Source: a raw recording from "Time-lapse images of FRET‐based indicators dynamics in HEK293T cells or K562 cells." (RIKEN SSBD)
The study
Clustered protocadherins are cell-surface adhesion proteins involved in neuronal self-recognition. Two separately transfected HEK293T populations were mixed and imaged live 24 h later on an Olympus FV1000 confocal (60x, one plane). One expresses mouse protocadherin γB2 with the FRET donor mTurquoise2 in extracellular domain EC1, the other γB2 with the acceptor Venus in EC5. Both lack the intracellular domain. Top panel, cyan: donor, 405 nm excitation. Bottom, yellow: acceptor excited directly at 515 nm, not a FRET channel. Both show the same 27.6 x 7.2 µm field. 60 frames, about 1.07 s apart, 0 to 63.1 s. Between frames 10 (9.7 s) and 11 (10.9 s), a brief full-power 515 nm pulse was aimed at a 2.8 µm circle (not drawn), about 26% from the left and 38% from the top of each panel, to bleach Venus. Lightly smoothed, enlarged 3x (0.046 µm per pixel), fixed contrast per channel, no drift or fading correction.

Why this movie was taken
It is one of several matched-pair recordings with original (pre-optimization) linkers, in a collection comparing original with optimized linkers and matched with mismatched pairs. Donor brightening in the bleached spot would indicate FRET there.

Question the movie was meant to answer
Does donor signal in the targeted circle change after the pulse, compared with the rest of the contact, and how does each channel behave over the minute?

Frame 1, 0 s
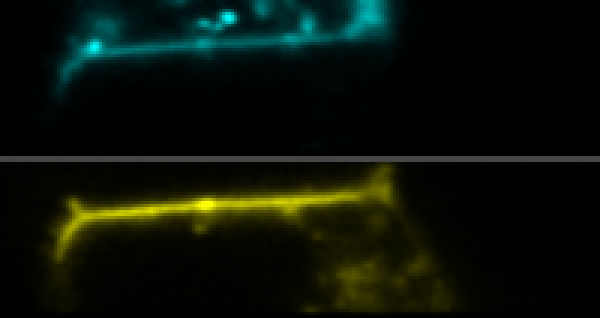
Two HEK293T cells are held together by clustered protocadherin γB2, with donor-tagged molecules on one membrane and acceptor-tagged molecules on the other. In the crystal structure of γB2 itself, two molecules pair antiparallel through EC1–EC4 (PMC5106212), which places EC1 of one near EC4–EC5 of its partner. Trans binding should therefore bring mTurquoise2 close to Venus, and cis association along each membrane can build larger lattices. Without the intracellular domain, these proteins report mainly extracellular binding.

Both proteins line the same narrow junction and follow its bend at one end, so the contact is already established. Venus is much brighter there than along its cell's faint free edge, as expected if trans partners trap γB2 at the contact. The donor cell also holds bright internal puncta, probably secretory or endosomal compartments, and the acceptor cell has a diffuse intracellular pool; neither pool can pair across the junction.

Overlap at this resolution does not prove nanometre proximity. The coming pulse will destroy Venus in one stretch of contact: if Venus was quenching mTurquoise2, the donor there should brighten relative to the rest of the junction. Any Venus recovery will report how freely γB2 exchanges within the contact. This is the unbleached baseline, with Venus continuous through the target.

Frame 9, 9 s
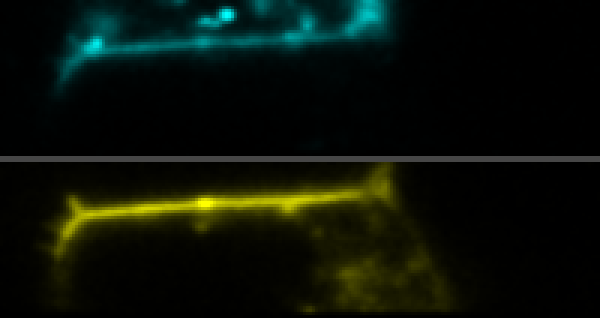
The γB2 contact stays essentially unchanged over these nine seconds. Both proteins still line the whole junction, including the stretch to be bleached, and there is no local donor rise or Venus loss. Venus dims slightly overall, probably because repeated imaging bleaches it, so any change after the pulse must be judged against the rest of the contact.

The Venus-rich spot near mid-junction holds its place just beyond the target, with a faint donor swelling opposite. A persistent enrichment fits a stable γB2 cluster or a small membrane fold, but a steady pattern can also hide continuous molecular exchange, which only the bleach can test.

The donor cell's organelles are more mobile: the bright punctum near the bent end becomes less compact, probably as a vesicle moves or leaves the focal plane. Such intracellular donor could mimic a FRET change if it drifted into the target, but none clearly does so here.

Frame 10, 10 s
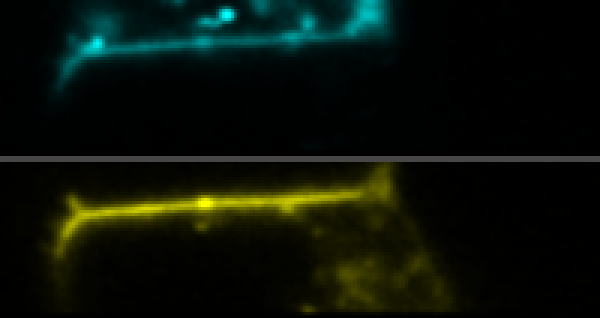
The γB2 junction is still intact and unbleached; this is the last moment before the pulse. Venus-tagged molecules line the targeted stretch continuously, with no gap the width of the 2.8 µm circle. Over the ten seconds so far Venus has faded by about 5%, in the target and in the rest of the contact alike, as repeated imaging would cause.

mTurquoise2 in the target has stayed level to within 1–2%, which is also its frame-to-frame variation. That steadiness is what makes it a usable baseline, but with the acceptors intact it says nothing for or against FRET: Venus could be quenching its trans partners, or the tags could be too far apart to couple.

The Venus-rich spot just beyond the target persists. The donor cell's punctum near the bent end stays where it was, outside the target.

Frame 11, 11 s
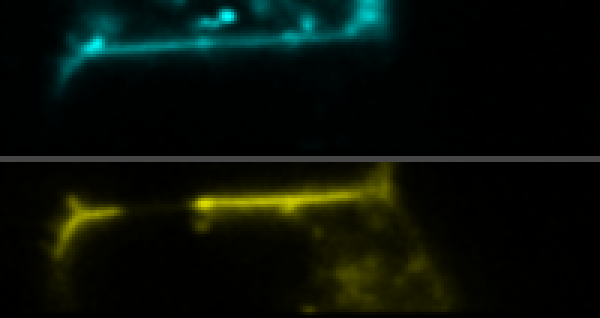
The pulse destroys Venus in one stretch of the contact, and the facing mTurquoise2 brightens at once. Venus falls to about 9% of its earlier level over roughly 3.4 µm, while the donor there rises by about 16% against a frame-to-frame variation near 1%. mTurquoise2 elsewhere along the unbleached contact changes by no more than about 1%. The gain follows the Venus loss along the junction and is smaller in the partly bleached flank toward the bent end. This is what release from FRET predicts: the γB2 molecules are probably still bound, but their acceptors can no longer take the donors' energy.

The apparent FRET efficiency is about 14%, averaged over all donors in the stretch. That could mean every donor sits roughly 8 nm from its acceptor, given a Förster distance near 5.9 nm for this kind of pair (PMC5607329), or that closer pairs are mixed with unpaired donors. One caution applies: intense yellow-excitation light alone raised CFP and Cerulean by 10–15% in other cells (PMC3072413), and whether mTurquoise2 does the same is not tested here.

The gap's edges are steep, so little unbleached γB2 has entered within about a second. Venus also drops by about a quarter in the bright spot at the other border, probably from stray pulse light.

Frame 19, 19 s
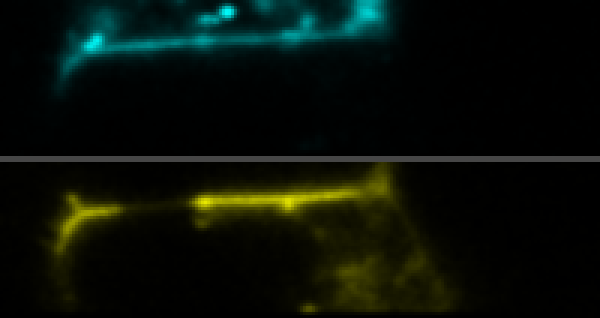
Venus-tagged γB2 is barely moving along the junction. Eight seconds on, the bleached gap is still about 3.4 µm wide and its borders are as steep as just after the pulse. A freely diffusing membrane protein (typically about 0.1 µm²/s or more) would have blurred those borders by a micrometre or so, so most γB2 here is effectively held in place. Because these proteins lack the intracellular domain, the restraint is probably extracellular: trans pairs cross-linked by cis contacts into a lattice. γB4 without its intracellular domain forms such an ordered zigzag array between HEK293 cells (PMC11830823). Membrane crowding could add to it.

Venus inside the gap creeps up by about three percent of its original level and then levels off, without the borders softening. That could be a small mobile minority or Venus molecules recovering from a reversible dark state.

The Venus-rich spot at the gap border stays at its lowered level rather than draining into the gap, which favours stray pulse light over fast exchange for its earlier dimming.

mTurquoise2 in the gap holds its step, about 18% above its earlier level, while the unbleached contact beyond the Venus-rich spot is up by only about 2%. A lasting rise facing lasting acceptor loss fits continued release from FRET.

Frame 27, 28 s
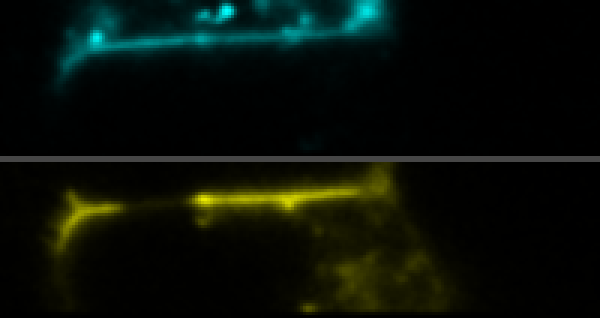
ΓB2 stays locked in place along the junction. About 17 s after the pulse, the Venus gap keeps its width and steep borders, with only about 12% of the original signal inside. Even diffusion near 0.01 µm²/s would by now have softened those borders by roughly half a micrometre, so most acceptor molecules are slower than that. Insertion of fresh, fluorescent γB2 from inside the cell is also negligible on this timescale.

mTurquoise2 through the gap is steady at about 17% above its own level before the pulse, while the contact beyond the Venus-rich spot has returned to within about 1% of its own. The brighter donor stretch is therefore not just an uneven distribution of donor molecules. It persists because the acceptors facing those donors are still bleached and are not being exchanged for fluorescent ones.

The donor cell's punctum near the bent end rounds up and shifts by about 0.2 µm inward from the junction, mostly around 22–25 s, as a mobile vesicle or a pair separating in depth might. It remains outside the gap.

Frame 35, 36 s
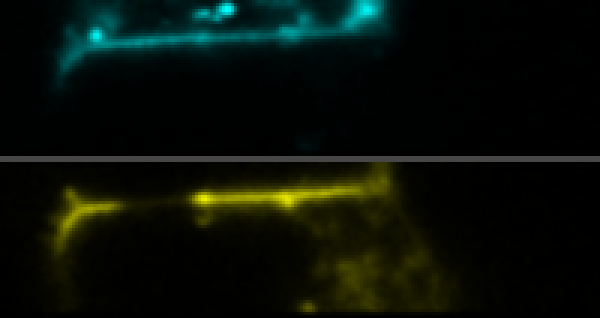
ΓB2 remains immobilised at the contact about 25 s after the pulse. The Venus gap keeps its width and abrupt borders, with only a trace inside, and the neighbouring Venus-rich spot has not spread into it. A small Venus-positive hook extends from that spot into the acceptor cell, so a membrane fold is at least as plausible there as a dense γB2 cluster.

mTurquoise2 in the bleached stretch does not dim: it stays about 18% above its earlier level, with the unbleached contact beyond the spot within about 2% of its own. With Venus not returning, nothing re-quenches these donors. The steadiness also shows that the donor is scarcely fading under repeated imaging and that focus has held along the junction.

Both membranes and the donor punctum at the bent end shift together by about 0.1 µm toward the donor cell. The acceptor cell's internal pool moves the same way, so stage drift is likelier than movement of the junction itself.

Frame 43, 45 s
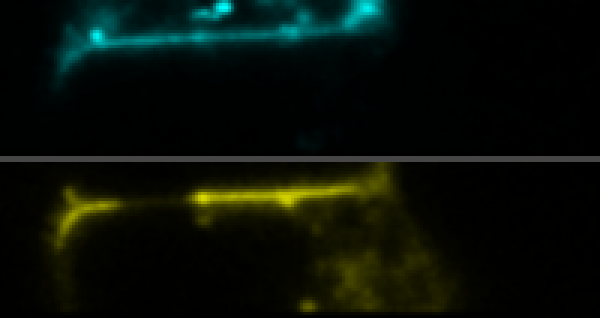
The junction changes little over these nine seconds, and γB2 on the acceptor cell stays locked in place. About 34 s after the pulse, the Venus gap is still about 3.4 µm wide with steep borders and only a trace inside. Diffusion at even 0.005 µm²/s should by now have blurred those borders by about half a micrometre, so most of this γB2 is slower still.

That does not mean each trans bond is long-lived: a molecule could unbind and rebind locally without travelling along the lattice. The test also covers only the acceptor side, since mTurquoise2 was not bleached.

Venus fades slightly along the unbleached contact and in the acceptor cell's internal pool, as expected from repeated imaging. mTurquoise2 in the gap remains about 17% above its level before the pulse and the unbleached contact stays within about 3% of its own, so the apparent FRET release neither grows nor decays. Deeper in the donor cell, a bright punctum shifts by about 0.15 µm, consistent with a vesicle moving independently of the anchored contact.

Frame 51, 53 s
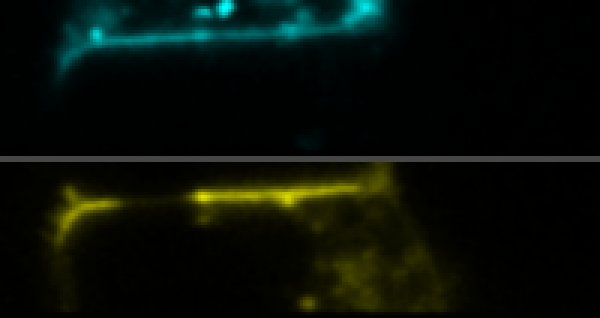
The γB2 contact holds its pattern. About 42 s after the pulse, the Venus gap still has its width and steep borders, so neither lateral exchange nor delivery from inside the acceptor cell visibly refills it. mTurquoise2 through the gap keeps its raised level, about 18% above that before the pulse, with no further change. A donor spot opposite the Venus-rich border becomes slightly more distinct, but only by as much as it fluctuates. The facing Venus lost about a quarter of its signal at the pulse, so a small FRET release there would have come then rather than now.

The junction, donor puncta and the acceptor cell's internal pool all shift slightly toward the donor cell, which makes stage drift likelier than junction movement. The deeper donor punctum separates more clearly from its neighbour, consistent with independent vesicle movement.

A punctum in the acceptor cell several micrometres away, which drift has carried fully into the field, also has faint donor-channel signal. Relative to its Venus, that signal is several times stronger than in the acceptor cell's internal pool, so Venus bleed-through alone is unlikely. It could be an autofluorescent lysosome, or γB2 internalised from the donor cell; these frames cannot distinguish them.

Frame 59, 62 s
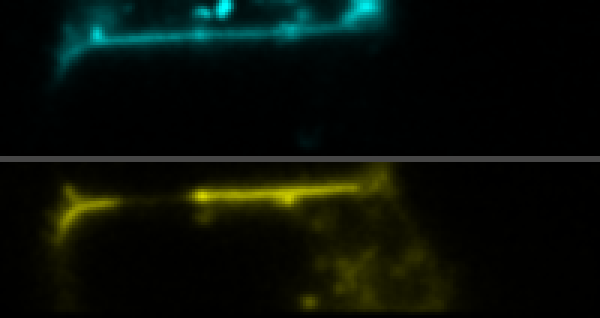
The matched γB2 contact ends the minute as it stood just after the pulse. About 52 s on, the Venus gap is still about 3.4 µm wide, its borders have softened by no more than a tenth of a micrometre or so, and only about 12% of the original signal lies inside. Acceptor-side γB2 has therefore exchanged almost nothing with its neighbours, and diffusion for most of it is probably below about 0.001 µm²/s. A trans/cis lattice would explain this, although pulse-induced crosslinking could also slow proteins locally, and no unpaired membrane was bleached for comparison.

Venus continues to fade slightly along the intact contact and in the acceptor cell's internal pool, whose patches also rearrange as organelles move or leave focus.

mTurquoise2 in the gap is still about 18% above its level before the pulse, while the unbleached contact is up by about 4% at most. Acceptor loss was thus followed by an immediate, local and lasting donor rise, as expected if γB2 pairs across the junction bring the tags within FRET range. Light-induced brightening of the donor itself could contribute, and a mismatched pair given the same pulse would show how much.

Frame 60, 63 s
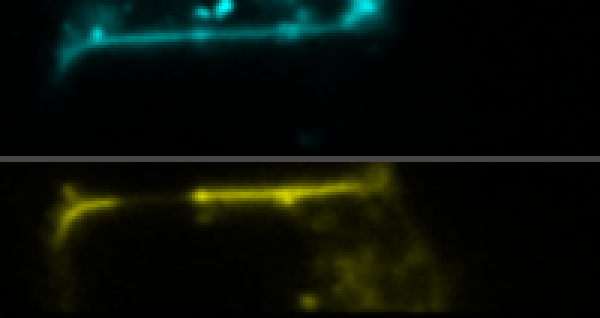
The γB2 contact does not visibly change in this last second. The Venus gap keeps its width, and the enriched spots at its border and further along the junction stay in place. About 52 s of almost no refilling therefore still points to γB2 that is held in place on the acceptor side, most likely by trans and cis contacts. The acceptor cell's internal Venus patches shift shape slightly, no more than organelle jitter or frame-to-frame noise would produce.

mTurquoise2 still runs unbroken through the gap, almost a fifth brighter than before the pulse. The minute thus pairs lasting local acceptor loss with a modest, lasting donor rise in the same place, and slight fading of Venus elsewhere. That supports FRET across this contact even with the original linkers, at an apparent efficiency near 15%. Adhesion itself is unaffected by the bleach: the two membranes stay aligned throughout.

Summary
Clustered protocadherin γB2 joins two HEK293T cells, with mTurquoise2-tagged molecules on one membrane and Venus-tagged molecules on the other. Both line one narrow junction at 0 s, and neither changes there much before the pulse. In the γB2 crystal structure two molecules pair antiparallel through EC1–EC4 (PMC5106212), which should bring the EC1 and EC5 tags near each other.

By 11 s the pulse has removed about 90% of Venus from roughly 3.4 µm of contact, and mTurquoise2 facing it brightens at once by about 16%. Both changes last to 63 s. The Venus gap keeps its width and steep borders, so most acceptor-side γB2 is held in place, probably by trans and cis contacts, since the intracellular domain is absent. Neither lateral entry nor new delivery refills the gap beyond a few percent in the first seconds.

Unbleached Venus slowly fades, while mTurquoise2 does not. Both cells shift together by about 0.4 µm, probably through stage drift, and donor-cell vesicles rearrange independently.

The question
Yes, the donor changes. Followed along the drifting junction, mTurquoise2 in the bleached stretch steps up by about 16% between 10 and 11 s, against a frame-to-frame variation near 1%, and stays 17–18% above its baseline for the rest of the minute. The unbleached contact changes by about 1% at the step and by 1–4% afterwards. The rise follows the Venus loss along the contact, including a smaller rise in the partly bleached flank. This fits FRET release, with an apparent efficiency near 15%.

Venus is continuous at 10 s, falls to 9% in the target at 11 s, creeps to about 12% and stays there, with gradual fading elsewhere.

Two other matched recordings with these original linkers give similar rises (16–20%), and three with optimized linkers give larger ones (31–48%). The main alternative is that the pulse itself brightens the donor: yellow-excitation light raised CFP and Cerulean by 10–15% elsewhere (PMC3072413), close to the rise here. That effect alone would not readily explain the larger rises with optimized linkers. A mismatched pair or a donor-only contact given the same pulse would settle its share.

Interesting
1. Acceptor-side γB2 barely exchanges for 52 s without its intracellular domain; the gap borders limit diffusion of most of it to below about 0.001 µm²/s. An extracellular lattice could hold it, as γB4 lacking its intracellular domain forms an ordered array between HEK293 cells (PMC11830823). I am confident of the slow exchange, but only moderately of the cause. Bleach unpaired membrane and mismatched or cis-interface-mutant contacts, and bleach the donor side as well.

2. A punctum inside the acceptor cell, several micrometres from the junction, carries Venus and faint donor-channel signal, clearest once drift brings it fully into the field at 28–63 s. Relative to Venus, the signal is several times stronger than in the cell's internal pool, so bleed-through alone is unlikely. The acceptor cell might have internalised partner γB2 from its neighbour, as endothelial cells do with VE-cadherin (PMC3946293). Confidence is low, because autofluorescence could explain it. Image Venus-only cells and cells without tags, then test with a lysosome marker and endocytosis inhibitors.

3. Two enriched spots, one at the gap border and one farther along, appear in both proteins and persist throughout. They could be paired γB2 clusters, or folds where more membrane lies in the optical section; the Venus hook at the first favours a fold there. I am confident they persist but unsure of their nature. Compare γB2 with a uniform membrane dye, or use electron microscopy.

